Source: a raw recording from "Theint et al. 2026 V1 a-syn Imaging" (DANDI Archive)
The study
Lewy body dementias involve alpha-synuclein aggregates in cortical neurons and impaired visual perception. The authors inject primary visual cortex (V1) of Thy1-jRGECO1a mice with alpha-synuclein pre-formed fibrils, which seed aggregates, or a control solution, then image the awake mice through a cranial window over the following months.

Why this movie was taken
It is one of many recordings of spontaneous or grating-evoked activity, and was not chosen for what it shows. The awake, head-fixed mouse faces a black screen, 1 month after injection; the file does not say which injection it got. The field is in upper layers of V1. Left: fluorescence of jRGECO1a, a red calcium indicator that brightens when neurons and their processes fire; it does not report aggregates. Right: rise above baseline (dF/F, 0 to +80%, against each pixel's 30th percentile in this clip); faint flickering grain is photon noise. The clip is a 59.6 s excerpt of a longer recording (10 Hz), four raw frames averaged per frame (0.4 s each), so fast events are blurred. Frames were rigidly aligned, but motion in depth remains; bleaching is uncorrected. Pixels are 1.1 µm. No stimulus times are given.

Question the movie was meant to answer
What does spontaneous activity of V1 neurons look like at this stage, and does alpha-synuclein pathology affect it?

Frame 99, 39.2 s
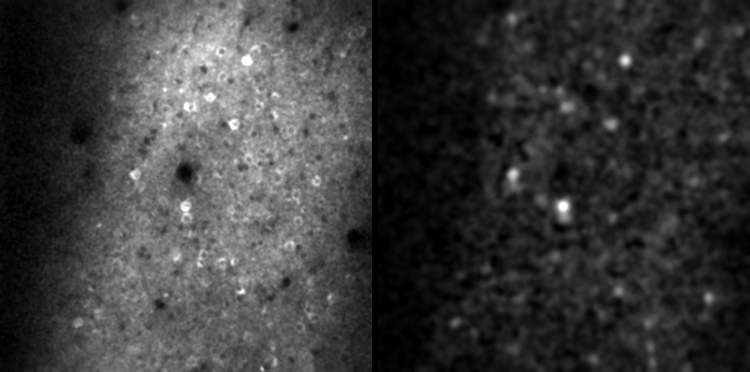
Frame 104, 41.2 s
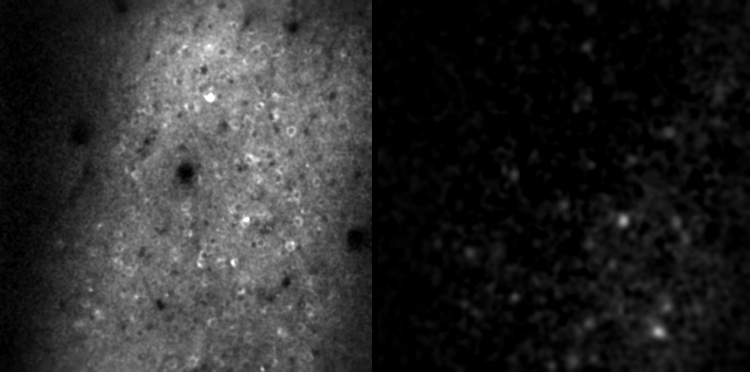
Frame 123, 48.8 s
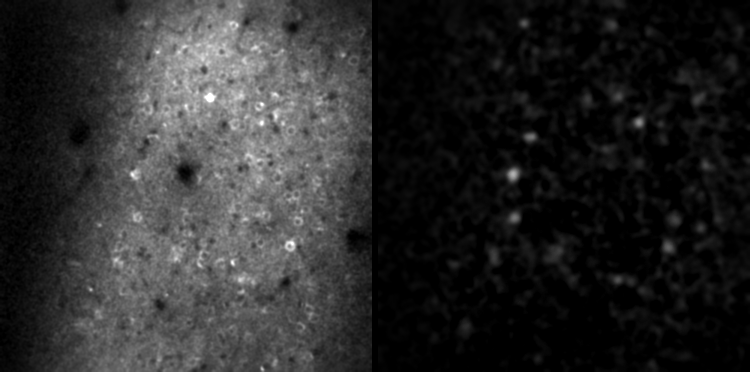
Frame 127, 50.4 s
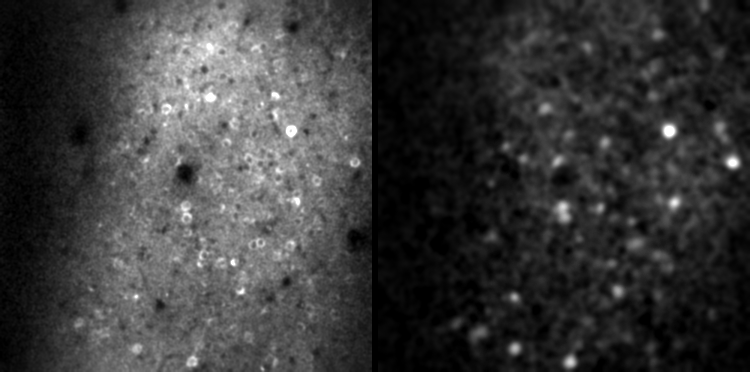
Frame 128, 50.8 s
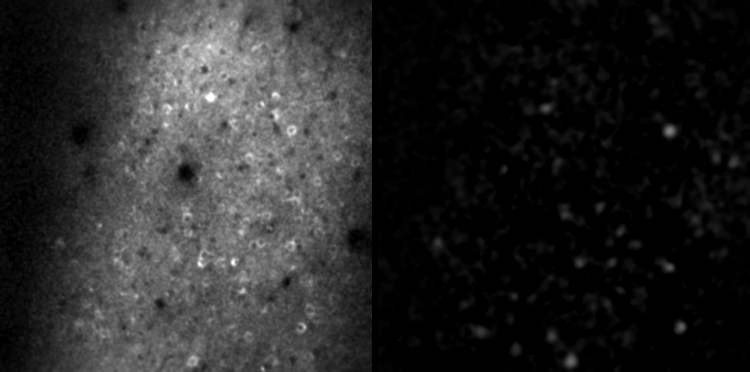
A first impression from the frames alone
Neuropil event confined to half of the field, with a fairly sharp border. Seen: at 45.6 s neuropil and many somata rise in the lower half (about 17% in my notes) while the upper half stays near 2-3%, except for one very bright neuron. At 41.2 s the residual neuropil signal also lingers in the lower part. Inference: input may reach separate territories of V1, such as a retinotopic patch, an area border or one axonal projection, so the field is not one unit. Alternatives are a tilted plane moving in depth, or line-by-line scanning: an event starting late in the last of the four averaged raw frames would light only the later-scanned lines. A lower-half lag at 41.2 s is harder to explain by scan order alone, because an offset caught mid-scan should darken the lower half first.

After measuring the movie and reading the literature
Brief background glow in half the field
Once in a one-minute recording, the diffuse glow around neurons in a mouse's visual cortex rose by about 16% in one half of the view for roughly a second while the other half stayed near baseline, most likely a strong but otherwise ordinary local fluctuation of activity.

Which input drove this event cannot be tested here: there are no 10 Hz frames, z-stack, retinotopic map or behaviour. What can be said is that one event, in one clip of one mouse, is real. At 45.6 s diffuse fluorescence in the lower part of the V1 field was 16.5% above baseline and in the upper part 2.4%; the imbalance was there 0.4 s before and after (8.1% vs -0.1%; 6.3% vs 1.4%) and then vanished. Dark and bright pixels brightened together, as expected of neuropil and its scattered light. With that background subtracted, few cell-like spots were active (3 of 49 below, 3 of 72 above).

Sequential scanning and four-frame averaging could make one half-lit frame, not three in a row, and gradients in this clip do not follow the rate of change of the mean. The excerpt hides whether the event recurs in the remaining four minutes. Focus was checked on nuclei and vessel shadows: their contrast and gain in the lower half were unchanged, where a 1 px blur would give a 4 SD shift. The low pattern match at the peak (z=-2.1) came from active spots and disappeared once they were masked. Depth motion is unlikely, not excluded.

'Sharp' does not hold: the transition takes about 133 µm at the peak and 96 µm a frame earlier, and it tilts. Nor is a fixed border shown. Without the event, pairs straddling the line are no less correlated than side-by-side pairs, although injected signals show that this test misses weak borders. The same field viewing gratings shows a gradual change. The 41.2 s example lies lower right and is about 1.4 SD.

A smooth top-bottom mode, 13% of residual neuropil variance, exists without the event, as distance-declining coherence would give. The event's size is rare against surrogates (P=0.001-0.005; 0 of 300), so it is a strong burst. The number of confined frames is not raised here (P=0.84) or in any of the other five clips (P=0.37-1.0). Weaker examples occur in four of five, but the only one of similar size (mouse 969 frame 132) is that clip's worst-focus frame, so repetition is not established.

Best reading: a strong local burst within ordinary, distance-graded neuropil activity. Source and any link to alpha-synuclein are untested; injection type is unknown. Graded neuropil coherence, less uniform in quiet wakefulness, is published for mouse V1 (PMC5519560); what remains is a single half-field example. The source paper could not be opened.

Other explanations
1. Line scanning/averaging (about 1%): a late global event could light only later lines in one averaged frame; here three in a row are one-sided and the gradient does not follow the rate of change of the mean (r=0.04).
2. Depth motion/tilt (about 3%): dark-structure contrast -0.1260 (z=-0.08) and gain 0.999 (z=-0.05) in the lower half at frame 115; a 1 px synthetic blur would move them by 4 SD. Against: raw pattern match was low (0.768, z=-2.1), but becomes ordinary (43rd percentile) once active spots (7% of pixels) are removed. Real depth motion was not simulated, so a small shift remains possible.
3. Baseline, bleaching, display (about 2%): rise and fall in 1.2 s, recomputed from the fluorescence panel.
4. Fixed area border or axonal territory (about 12%): no specific correlation step in 139 remaining frames (adjacent bands 0.97-0.99; pairs across the line no lower than side-by-side pairs). Positive control: an injected independent lower-half signal is clear only at SD >=0.03; weaker ones (0.01-0.02) would be missed, and the real data show an isolated -0.024 at row 192 flanked by +0.033 and +0.027. A border carrying modest or rare signals is not excluded. Grating amplitude in the registered same field (r=0.84) grows gradually, 0.019 to 0.035, from a weak stimulus-frequency peak.
5. Alpha-synuclein or epileptiform event (about 2%): small, few somata, injection unknown.

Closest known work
Nearest, opened: PMC5519560 (passages): two-photon neuropil in mouse V1 layer 2/3, highly coherent, falling with distance, more heterogeneous in quiet wakefulness. Same: awake V1 neuropil with distance-graded coherence. Differs: OGB/GCaMP6s, responses to identical gratings, 200-250 µm fields, no half-field event in passages read. Left as new: one example of a half-field event over a wider field.
PMC10015011 (passages): more local voltage-wave patterns in awake mouse cortex; far coarser scale.
PMC5550430 (passages): interictal calcium events confined to part of visual cortex; drug-induced, orders of magnitude larger than visual responses.
PMC8643497 (passages): fibril-seeded mice, somatosensory cortex, raised synchrony during whisking; cells, not neuropil territories.
PMC5174115 (abstract only): review of spatial detail in slow-wave activity.

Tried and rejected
Scan skew regression: null in this clip. Focus: dark contrast, gain and match, with blur control and active-spot masking; null after masking. Across frames, match and L-U correlate at -0.28, weakly against us unless activity causes it. Fixed border: no specific step, limited sensitivity; the row-neighbour dip in a check was discarded because mean subtraction produces it. Recurrence: weaker events no more frequent than surrogates in any of 6 clips. Retinotopy from gratings: gradual only. Mouse 323 at 6 months did not register (r=0.04).

